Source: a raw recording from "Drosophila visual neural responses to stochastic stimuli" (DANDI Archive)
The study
The authors image neurons of the motion-detection circuit in the optic lobe of living fruit flies during visual stimulation. They alter ion channel expression in single cell types to ask how the timing of excitatory and inhibitory inputs affects the speed tuning of the direction-selective T4 (light edges) and T5 (dark edges) cells.

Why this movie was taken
It is one of many recordings and, going by its label (T4T5_GC6f_CacRNAi), a genetic control: a female carrying the cac RNAi transgene with no target cell type. T4 and T5 express GCaMP6f, which brightens as calcium rises; two-photon excitation at 930 nm. Left panel: fluorescence, fixed contrast. Right panel: dF/F against each pixel's 25th percentile in this clip, from -40.9% (black) to +469.6% (white), dim pixels damped. The clip covers 0 to 59.69 s in 195 frames, each averaging 4 raw frames (raw frames 1-780 of 12762), which blurs fast events; times assume 13 Hz (the series header's 3 Hz is taken to be an error). Smoothed by 1 px, enlarged 2x. Stored frames appear already motion-corrected, so black margins and jumps may occur; bleaching is uncorrected. Stripes or uniform background flicker are probably stray stimulus light. Stimulus identity and times, scale and orientation are not recorded. The clip was not chosen for its content and may be uneventful.

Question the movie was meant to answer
In this control fly, does the fluorescence of T4 and T5 neurons change during the session, and if so where and when?

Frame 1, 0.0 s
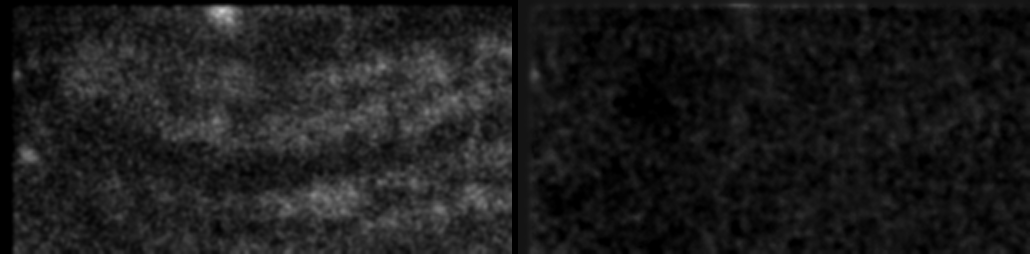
T4 and T5 neurons are the first direction-selective cells in the fly's motion pathway, and here they appear to be near resting calcium. From other work, T4 dendrites in the medulla read moving light edges and T5 dendrites in the lobula read dark edges. Each cell compares excitatory and inhibitory inputs arriving with different delays from neighbouring points in visual space, so it fires for one direction and a limited range of speeds. Four subtypes of each send axons to the lobula plate, one layer per cardinal direction. The dim, curved GCaMP6f bands, split by a darker gap, are probably these terminals in stacked layers, though the frame alone cannot rule out dendritic neuropil. The few compact bright spots at the margins could be cell bodies or bundled neurites.

The study asks how input timing sets speed tuning. Cacophony is the voltage-gated calcium channel that drives transmitter release, but the RNAi has no target cell type here, so the circuit should work normally.

GCaMP6f is faint and grainy along the bands, and dF/F is low nearly everywhere, with no layer standing out. That fits little synchronous activity at this moment, whether or not a stimulus is on. A driven response should raise calcium within particular layers or columns.

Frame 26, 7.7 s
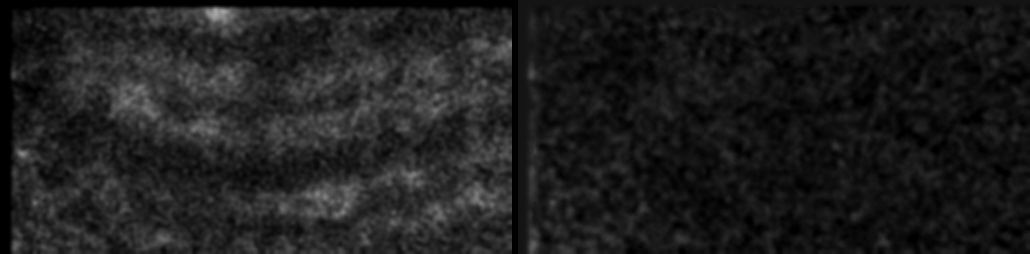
T4 and T5 neurons stay near baseline calcium through these first 7.7 s, with no sustained or layer-wide response. GCaMP6f outlines the same curved bands and dark gap, and dF/F remains low. A faint rise near 2.5 s, toward the end of the bands away from the marginal spot, is gone by 3.7 s and barely exceeds the noise, so it is at most a weak, local calcium transient.

The opposite end of the upper band is brighter now than at the start, but dF/F shows no clear rise there. Slight tissue movement through the focal plane could explain this as well as calcium could.

Quiet terminals fit direction-selective cells receiving no preferred motion, though a stationary or absent stimulus, or weak responses blurred by averaging, would look the same. The silence therefore says nothing yet about their tuning.

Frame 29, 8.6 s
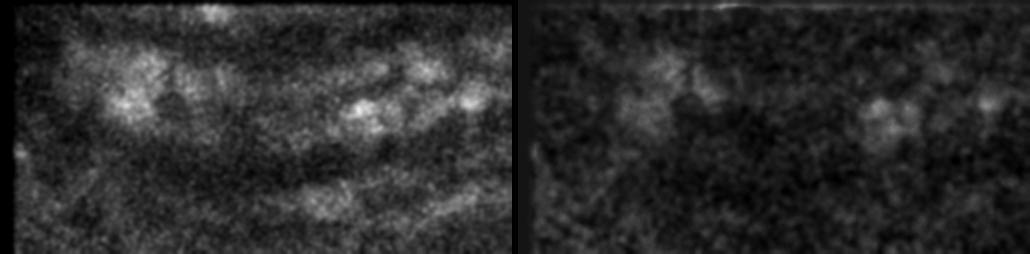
T4 and T5 neurons now show their first clear response, as calcium rises in separate clusters of the upper band. It starts by 8.0 s near one end, where the band already looked brighter. By 8.3 s a second group near the opposite end joins in, and by 8.6 s compact spots there are the strongest in dF/F. Lower-layer terminals at a similar position are only beginning to rise, and the middle of the upper band stays quiet.

A weaker background signal also climbs by about a quarter from 7.7 s, and does so even in the dark gap, where there are few terminals. That is probably stray light from a brightening display, so a stimulus probably begins here. The clusters rise far above it and are patchy, which favours calcium.

T4 and T5 terminals are arranged retinotopically, so these clusters probably serve different parts of visual space and were driven by local motion or brightening at slightly different times. The build-up over about 0.6 s outlasts GCaMP6f's rise to a brief event, suggesting continuing or successive input.

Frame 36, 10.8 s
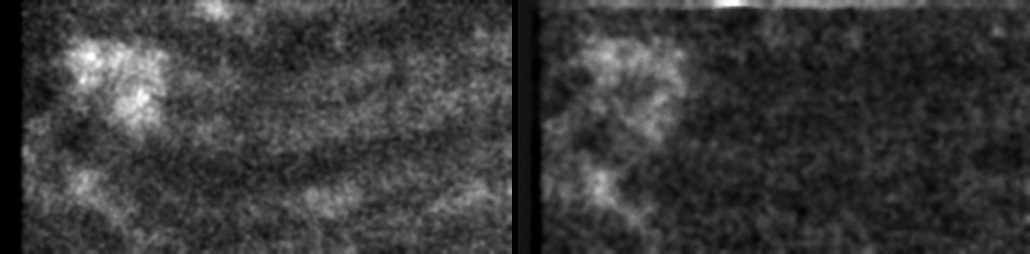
T4 and T5 activity leaves one end of the upper band and builds at the other, so different retinotopic groups are now being driven. The compact spots that led the dF/F at 8.6 s hold until about 9.8 s, while lower-layer terminals at a similar position peak, and both are nearly gone by 10.8 s. That fall is roughly as expected if their drive ended and GCaMP6f followed calcium clearance. The group at the opposite end stays active throughout, which requires sustained or repeated input, and between 10.2 and 10.8 s it expands into neighbouring terminals.

Across the dark gap, terminals near the same end also respond: a patch lights up at the margin at 10.2 s, then activity extends along an oblique strip by 10.5 to 10.8 s. A second layer is therefore probably recruited at a similar place in visual space. This stepwise recruitment could reflect a moving feature or successive local stimuli.

The background keeps rising in the gap as well as the bands and is now nearly double its opening level, so the overall brightening is probably display light. Only the local clusters are calcium responses.

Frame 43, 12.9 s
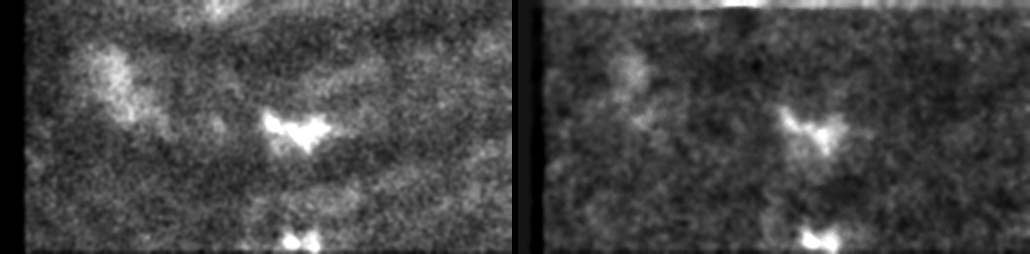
T4 and T5 activity now travels along the neuropil: successive retinotopic groups switch on and off, as expected if a moving edge sweeps across the visual field. In the upper band the calcium rise starts near the end at about 10.7 s, moves along the outer strip toward the middle by 11.7 s, and reappears by 12.6 s as a sharp cluster beside the dark gap. The oblique strip across the gap continues into the outermost layer there, and its active patch at the tissue margin keeps abreast of the upper front.

This parallel progression strengthens the moving-feature reading over unrelated local stimuli. The layer just across the gap stays almost silent, consistent with layer-selective drive. The background light climbs during the sweep and levels off near 12.9 s, which fits a bright edge filling the display. If so, T4 cells, which respond to brightness increments (PMC5582866), probably carry most of this wave.

The end group brightens again at 12.6 s, behind the front. The background does not fall then, so a trailing dark edge gets no support, and a second stimulus or repeated drive is possible.

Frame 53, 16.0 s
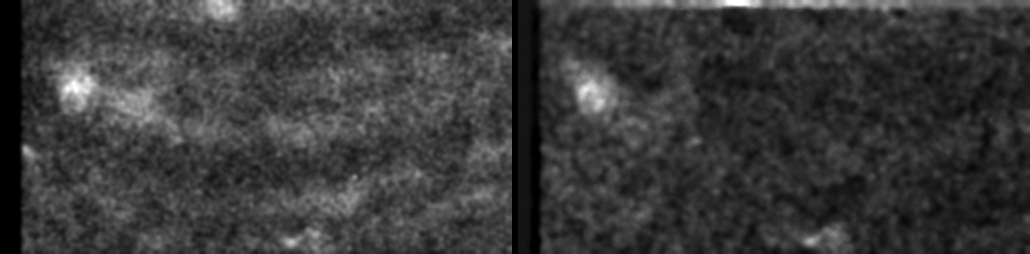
T4 and T5 neurons end this response, stay quiet for about a second, then begin a new one. The cluster beside the dark gap drops sharply by 13.5 s, and by 14.5 s it, the marginal patch and the end group have all faded. That speed fits drive that stopped around 12.9 s, with GCaMP6f then following calcium as it is cleared. Activity does not continue into the rest of the upper band, so the sweep stopped, left the region these cells view, or no longer matched their preferred motion. The background is still near its highest, so the cells fall silent under steady light, as expected for neurons that report moving edges rather than brightness.

At 16.0 s a compact group lights up abruptly at the extreme end of the upper band, outward of the terminals active at 12.9 s. Partly different cells are probably being driven, perhaps by a new stimulus. The background begins to drop and the tissue moves a little around then, so a change of focus may add to the jump. The marginal patch also returns weakly, far from the upper-band activity, so the two probably have separate inputs.

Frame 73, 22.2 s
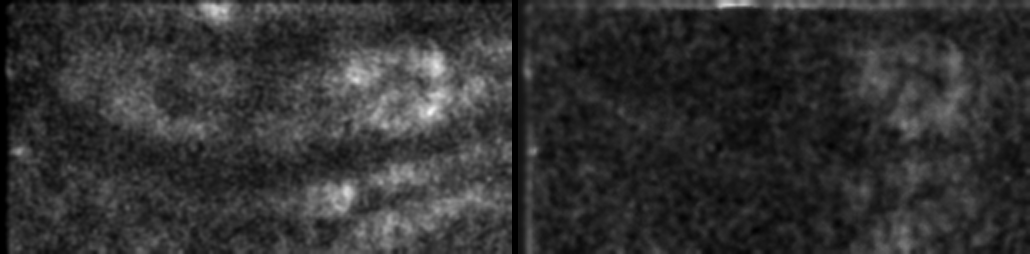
T4 and T5 neurons let one local response fade slowly, then begin a broader one elsewhere. The group at the extreme end of the upper band stays in place rather than spreading and weakens from 16.9 s to near baseline by 21 s. GCaMP6f normally clears within about a second of a brief event, so its terminals probably kept receiving weakening input, perhaps slow or repeated local motion, though slow focus drift could contribute. The marginal patch fades sooner, by about 18.5 s, so the two did not share exactly the same drive.

Between 21.5 and 22.2 s, calcium rises toward the opposite end, in clusters of the upper band and in strips across the dark gap. Several layers are thus active at roughly matching positions along the bands, which fits aligned retinotopic maps driven by a new stimulus. The background light, steady since about 18 s, starts to fall from about 21 s. A darkening stimulus, which would mainly engage T5, is therefore a reasonable guess. The tissue also shifts as this begins, so focus may sharpen these structures, but the unchanged remaining bands and the regional dF/F rise favour calcium.

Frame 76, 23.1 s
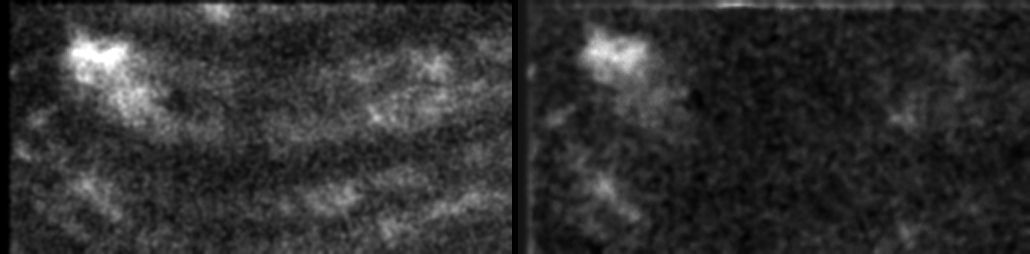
T4 and T5 activity switches from one end of the neuropil to the other within about 0.6 s. The terminals active at 22.2 s hold until about 22.5 s, then fall toward baseline, while calcium climbs at the extreme end of the upper band, in its outer strip. This rise is clear by 22.8 s and steep by 23.1 s, when a compact core gives the strongest dF/F here and neighbouring terminals join more weakly.

Across the dark gap at that end, a small patch near the tissue margin peaks around 22.8 s and is already fading as an oblique strip farther along brightens at 23.1 s. Several layers again respond at roughly matching positions, supporting aligned retinotopic maps. The order, margin first and then oblique strip, repeats the start of the sweep near 10.5 s, so another moving feature may be entering, although no front has yet moved inward.

The background light continues to fall, so this feature may be dark where the earlier one was probably bright. Opposite changes at the two ends argue against a global light or focus artefact.

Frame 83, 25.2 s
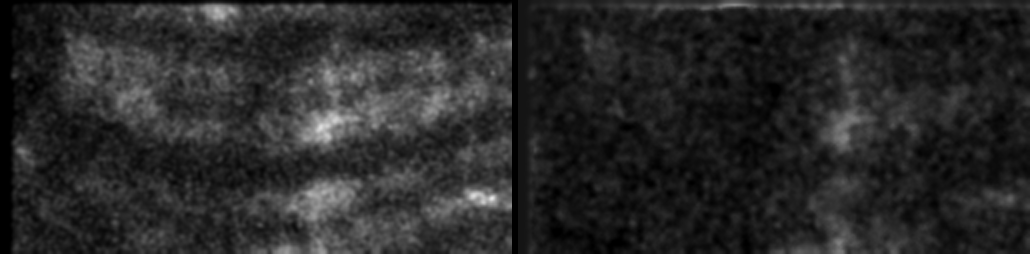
T4 and T5 activity sweeps inward from the extreme end of the upper band past mid-band, as expected if a moving feature drives successive retinotopic groups. The outer core falls from 23.1 s as its inner neighbours rise at 23.4 and 23.7 s, and a compact cluster beside the dark gap leads the dF/F by 24.0 s. Across the gap, weaker activity advances along the oblique strip in order. By 25.2 s terminals beyond mid-band light up in several layers at one position, where the front should have arrived, so this column is probably the same sweep rather than a new event or a stray-light stripe.

The front follows the route of the earlier sweep at about the same pace: in the outer layer across the gap, the same stretch takes about 1.7 s both times. Only the cluster beside the gap comes early. The same outer strips lead again, while the layer just across the gap responds little until 25.2 s, which suggests a shared preferred direction.

The background light falls throughout, which fits a dark edge and so T5 cells. T4 and T5 cells of one preferred direction share a lobula plate layer (PMC5582866), so the same strips could serve both. The outer end briefly re-brightens at 24.3 to 24.6 s.

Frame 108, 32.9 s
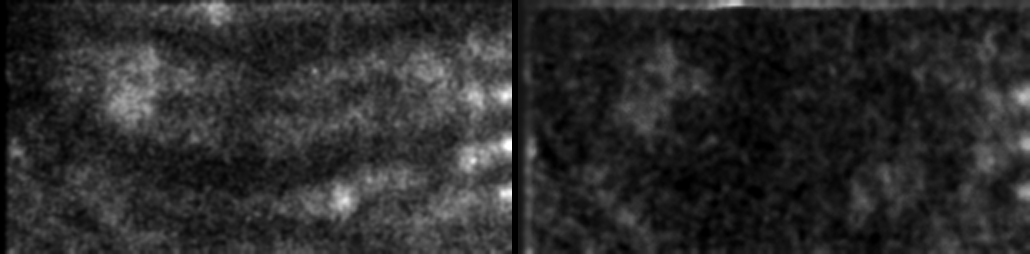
T4 and T5 neurons fall largely quiet for several seconds, then respond at both ends of the neuropil at once. The column of activity at 25.2 s has mostly gone by 26.5 s, consistent with brief drive. One compact, elongated structure across the gap, near the far end, instead peaks around 26.2 s and fades by 28.9 s, with its neighbours little changed. It is probably a small group of terminals or a neurite receiving its own input. From about 27 s a thin line near mid-band crosses the layers and the dark gap, then lingers faintly in one place until about 31 s. Its slightly oblique, fixed course fits a neurite or narrow column better than a stray-light stripe.

At 31.7 s calcium rises weakly at the extreme end of the upper band. A separate group farther in then switches on at 32.6 s, just as terminals in several layers at the opposite end do, where the lower layer led by about 0.3 s. The background light, low since about 26 s, starts to climb again at the same moment. The response thus resembles that of 8.0 to 8.6 s and probably marks the start of another brightening stimulus that reaches two retinotopic regions.

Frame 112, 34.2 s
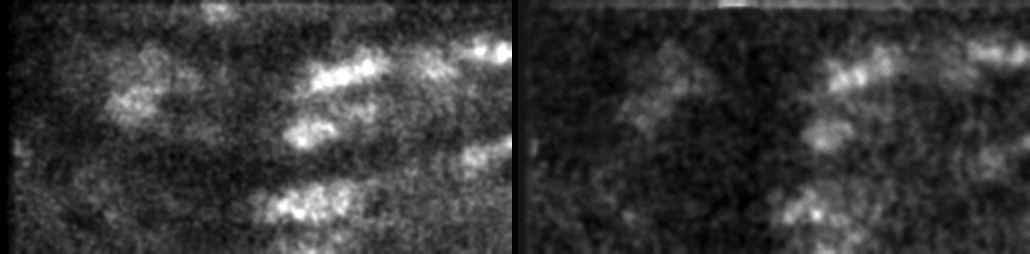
T4 and T5 neurons now carry a broad wave of activity from the far end of the neuropil toward mid-band, with several layers joining in. The lower layer across the dark gap leads: a compact group brightens sharply at 33.2 s, then inner neighbours join while its outer terminals fade. A strip in the upper band extends inward by 33.8 s, and a third strip between them lights up, then shifts inward. By 34.2 s their fronts lie at similar positions along the bands. The gaps show only the slow, uniform background rise, so stray light does not explain the strips.

Staggered recruitment fits a moving feature crossing aligned retinotopic maps, here opposite to the earlier sweeps, and the climbing background again suggests a bright edge and T4 drive. The layer just across the gap, nearly silent as the first sweep passed, is now among the strongest, as expected if it prefers this direction. Motion in one cardinal direction should mainly drive one lobula plate layer, but diagonal motion can engage the layers of both component directions (PMC5047565), which could explain the shared response.

The group at the opposite end stays in place, so it probably receives separate, sustained local drive.

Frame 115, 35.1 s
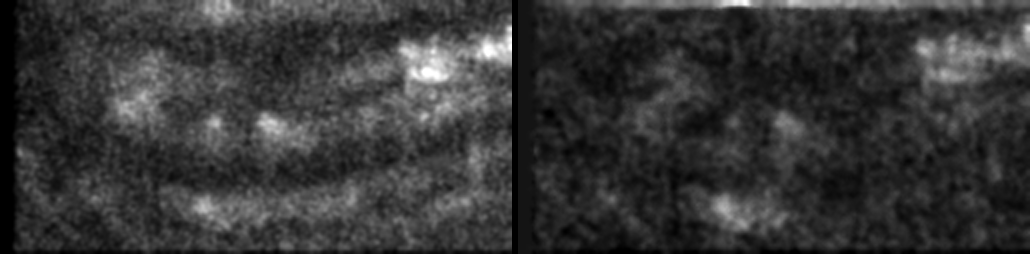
T4 and T5 activity carries the wave on past mid-band in two of the three layers, while the upper strip drops out. In the lower layer the leading terminals peak sharply at 34.5 s, and activity then passes to terminals farther inward by 35.1 s, as those behind fade. The strip between shifts to a compact group at its front at 34.8 s, which is already weak at 35.1 s, when a faint spot appears farther along. Their fronts stay roughly level, supporting a shared moving feature crossing aligned retinotopic maps. The weaker peaks at 35.1 s may reflect fewer or less well-matched cells at this place rather than a failing stimulus.

The upper strip's inner terminals fade after 34.5 s without the front advancing. Over the stretch ahead, that outer strip carried the opposite sweep near 11 to 12 s, so a different preferred direction is the likeliest reason, though the tissue also shifts here and focus may contribute. Behind it, a group toward the far end brightens at 34.5 s and stays active. A following edge or separate local motion could explain this; slow clearance alone could not explain the renewed rise. The group at the opposite end remains in place, as before.

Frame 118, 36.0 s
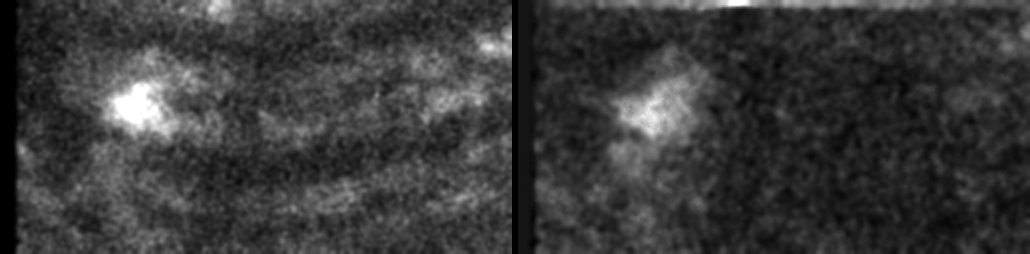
T4 and T5 activity has now almost crossed the neuropil, and the wave strengthens as it nears the end opposite to where it began. In the strip between the layers, the calcium rise passes from a faint spot at 35.1 s to a compact group at 35.4 s. It then spreads into the end group by 35.7 s, whose outermost part gives the strongest dF/F at 36.0 s as terminals behind it fade. Successive retinotopic groups are thus driven for well under a second each, over nearly 3 s in total. Along the stretch shared with the two earlier sweeps, the front moves at about the same pace, so the stimulus speed was probably similar and only its direction reversed.

In the lower layer, weaker activity shifts the same way, supporting shared retinotopic drive. The end terminals may receive a better-matched stimulus, or GCaMP6f may be adding to calcium left from their earlier activity.

The trailing group near the starting end dims by 35.7 s without advancing, so separate local motion now fits it better than a following edge. The background light is still climbing, as expected if a bright edge keeps filling the display.

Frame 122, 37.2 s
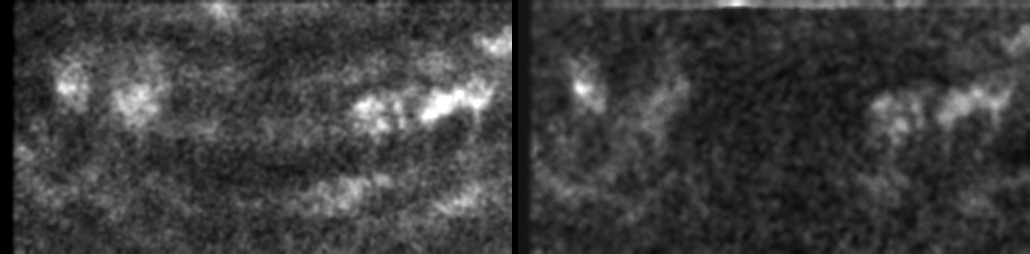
T4 and T5 activity takes its last step outward at the finishing end before a new response starts where the wave began. The end group splits its signal with a smaller, outermost group by 36.3 s. That group leads the dF/F at 36.6 s and then fades, while the terminals behind it drop quickly to a weak residue. A faint lower-layer patch moves outward in step and is lost by about 37 s. This fits the feature leaving the retinotopic region in view, with GCaMP6f then clearing.

At the opposite end, a strip in the upper band rises weakly from 36.6 s and strongly by 37.2 s, when a separate cluster farther inward switches on. Lower-layer terminals at similar positions rise only slightly. No front has advanced, and the background light is close to the top of its rise, so this could be local motion as the bright edge finishes, or a new feature entering. Slight tissue shift may add to the lower-layer brightening.

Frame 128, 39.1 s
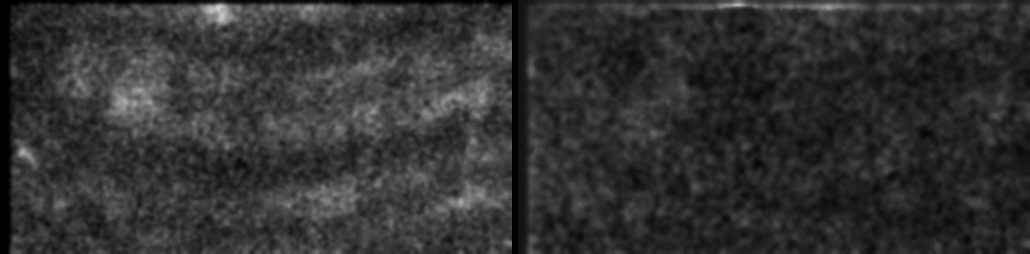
T4 and T5 neurons end this response near the far end without sending a wave across, and the imaged neuropil returns to near baseline. In the upper band, the outer strip fades after 37.5 s while the inner cluster, already active, peaks around 37.8 s. Lower-layer terminals at nearby positions brighten from 37.5 s and stay active until about 38.2 s, so several layers again share retinotopic drive. No front advances beyond the inner cluster, so brief local motion fits better than a new moving feature.

Both layers then dim together, reaching near baseline by 38.8 s. This suggests that their drive ended around 38.2 s and GCaMP6f followed calcium clearance, rather than activity passing to new cells. The background light stopped climbing at about the same time. The group at the opposite end had already faded by then, so it probably had separate input. Its remaining glow shows little dF/F but is a little above its level just before the wave, so slight residual calcium or a small focus change cannot be excluded.

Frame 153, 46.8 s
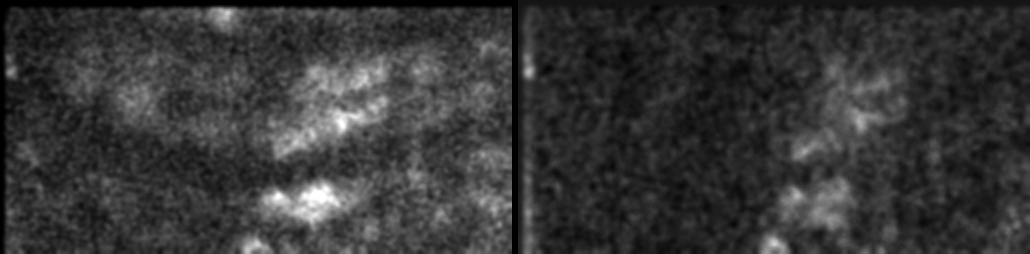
T4 and T5 neurons stay near resting calcium for over six seconds, then activity enters from the far end and reaches mid-band terminals across several layers. From 39.1 to 45.2 s GCaMP6f outlines only the dim bands and dF/F has no local peaks. The background light stays about 80% above its opening level throughout, so these cells are quiet under steady brightness, as expected for neurons that need moving edges.

From 45.5 s calcium rises weakly at the far end, in terminals on the lower side of the gap, and peaks there at 46.2 s. By 46.5 s it has jumped to a strong mid-band block: two parallel strips of the upper band and clusters across the dark gap, joined at 46.8 s by a compact patch at the tissue margin. The opposite end is still quiet. The order, far end first and mid-band about 0.3 s later, suggests a moving feature travelling inward rather than one appearing at mid-band.

The active groups line up as a slanted column, which supports aligned retinotopic maps, with terminals of different preferred directions probably driven from one region of visual space. The dim gap between strips argues against stray light as the source of the block.

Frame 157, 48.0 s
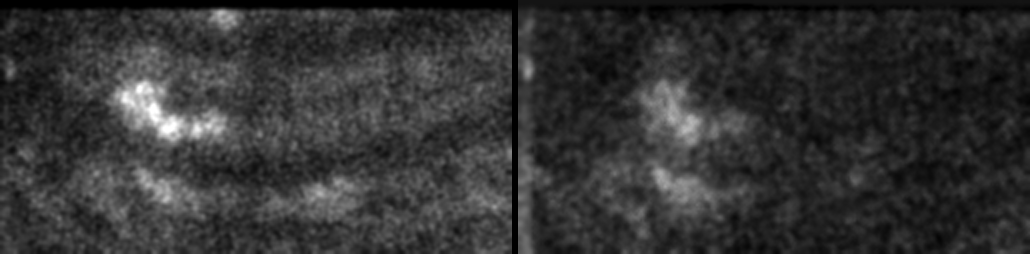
T4 and T5 activity leaves the mid-band block and sweeps on to one end of the neuropil in about 1.2 s, continuing the direction it entered with, as a moving feature would. By 47.1 s the second upper strip and marginal patch have nearly gone, while the remaining upper strip and the lower layer, the two that flank the dark gap, shift their calcium rise outward. Activity dips to small patches at 47.4 s, then surges by 47.7 s in compact groups farther along both layers. By 48.0 s the upper band's end group leads the dF/F, while the terminals just behind it and the lower layer weaken.

The two fronts stay roughly level, supporting shared drive to aligned retinotopic maps, and their pace matches the earlier sweeps. The same two strips carried the wave of 34.5 to 36 s, which travelled the same way, whereas the outer strips led when activity ran in the opposite direction. That pattern fits layers with opposite direction preferences. The dip and surge probably reflect uneven local contrast or differences between cells, though a slight focus change could contribute. The background light is only just beginning to fall, so the sign of this edge is not yet clear.

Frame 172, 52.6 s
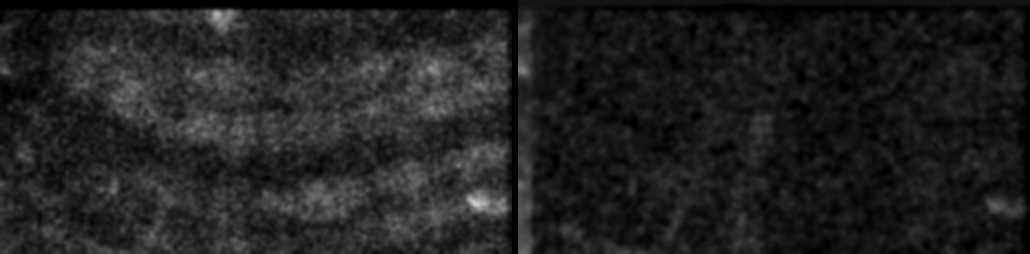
T4 and T5 neurons finish the outward sweep, with the upper band going one step farther than the lower layer, then settle toward resting calcium. Lower-layer activity keeps abreast, though weaker, until 48.3 s and fades by 48.9 s, while the upper front reaches the extreme end at 48.6 s as terminals behind it fade. By 49.5 s the end group retains only a weak glow, consistent with the feature leaving its receptive fields and GCaMP6f clearing. The background light drops steeply between 48.6 and 49.8 s, so this was probably a dark edge, driving mainly T5.

A weaker response appears at the opposite end from 49.5 s, holds across upper-band terminals until about 51.5 s and then fades without advancing. Local or poorly matched motion probably drives it. A thin line there crosses even the dark gap. Another near mid-band retraces, from about 50 s, the oblique line seen from 27 to 31 s. That recurrence at one tissue position fits neurites better than stray light.

At 52 to 52.6 s a compact spot near the tissue margin brightens. It is the elongated structure that peaked at 26.2 s, so a weaker calcium transient in the same terminals is likely, though tissue shift may add to it.

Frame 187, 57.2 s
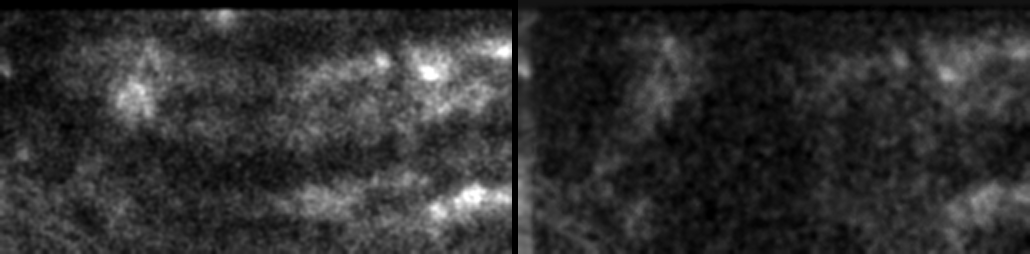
T4 and T5 neurons rest near baseline calcium for about three more seconds, then respond at both ends of the neuropil, with the lower layer leading. The compact marginal spot from 52.6 s has faded by 53.5 s. By 56.6 s a longer strip of lower-layer terminals including that place lights up.

The upper band above that strip is still quiet at 56.6 s but strongly active by 57.2 s, with compact cores and weaker neighbours. An upper-band cluster at the opposite end, barely raised at 56.6 s, has also grown. Mid-band and the dark gap show only a slight, even rise that begins at 56.6 s and is probably display light, so the clusters are local calcium.

This is the third time that both ends brighten as the background starts to climb, after 8.0 and 32.6 s, about 24 s apart each time. A repeating stimulus probably begins here. The staggered layers probably reflect subtypes with different preferred directions, or slightly different receptive fields, viewing similar parts of visual space. Two separated active regions suggest a broad stimulus, or a brightening seen by both, and no travelling front is evident yet.

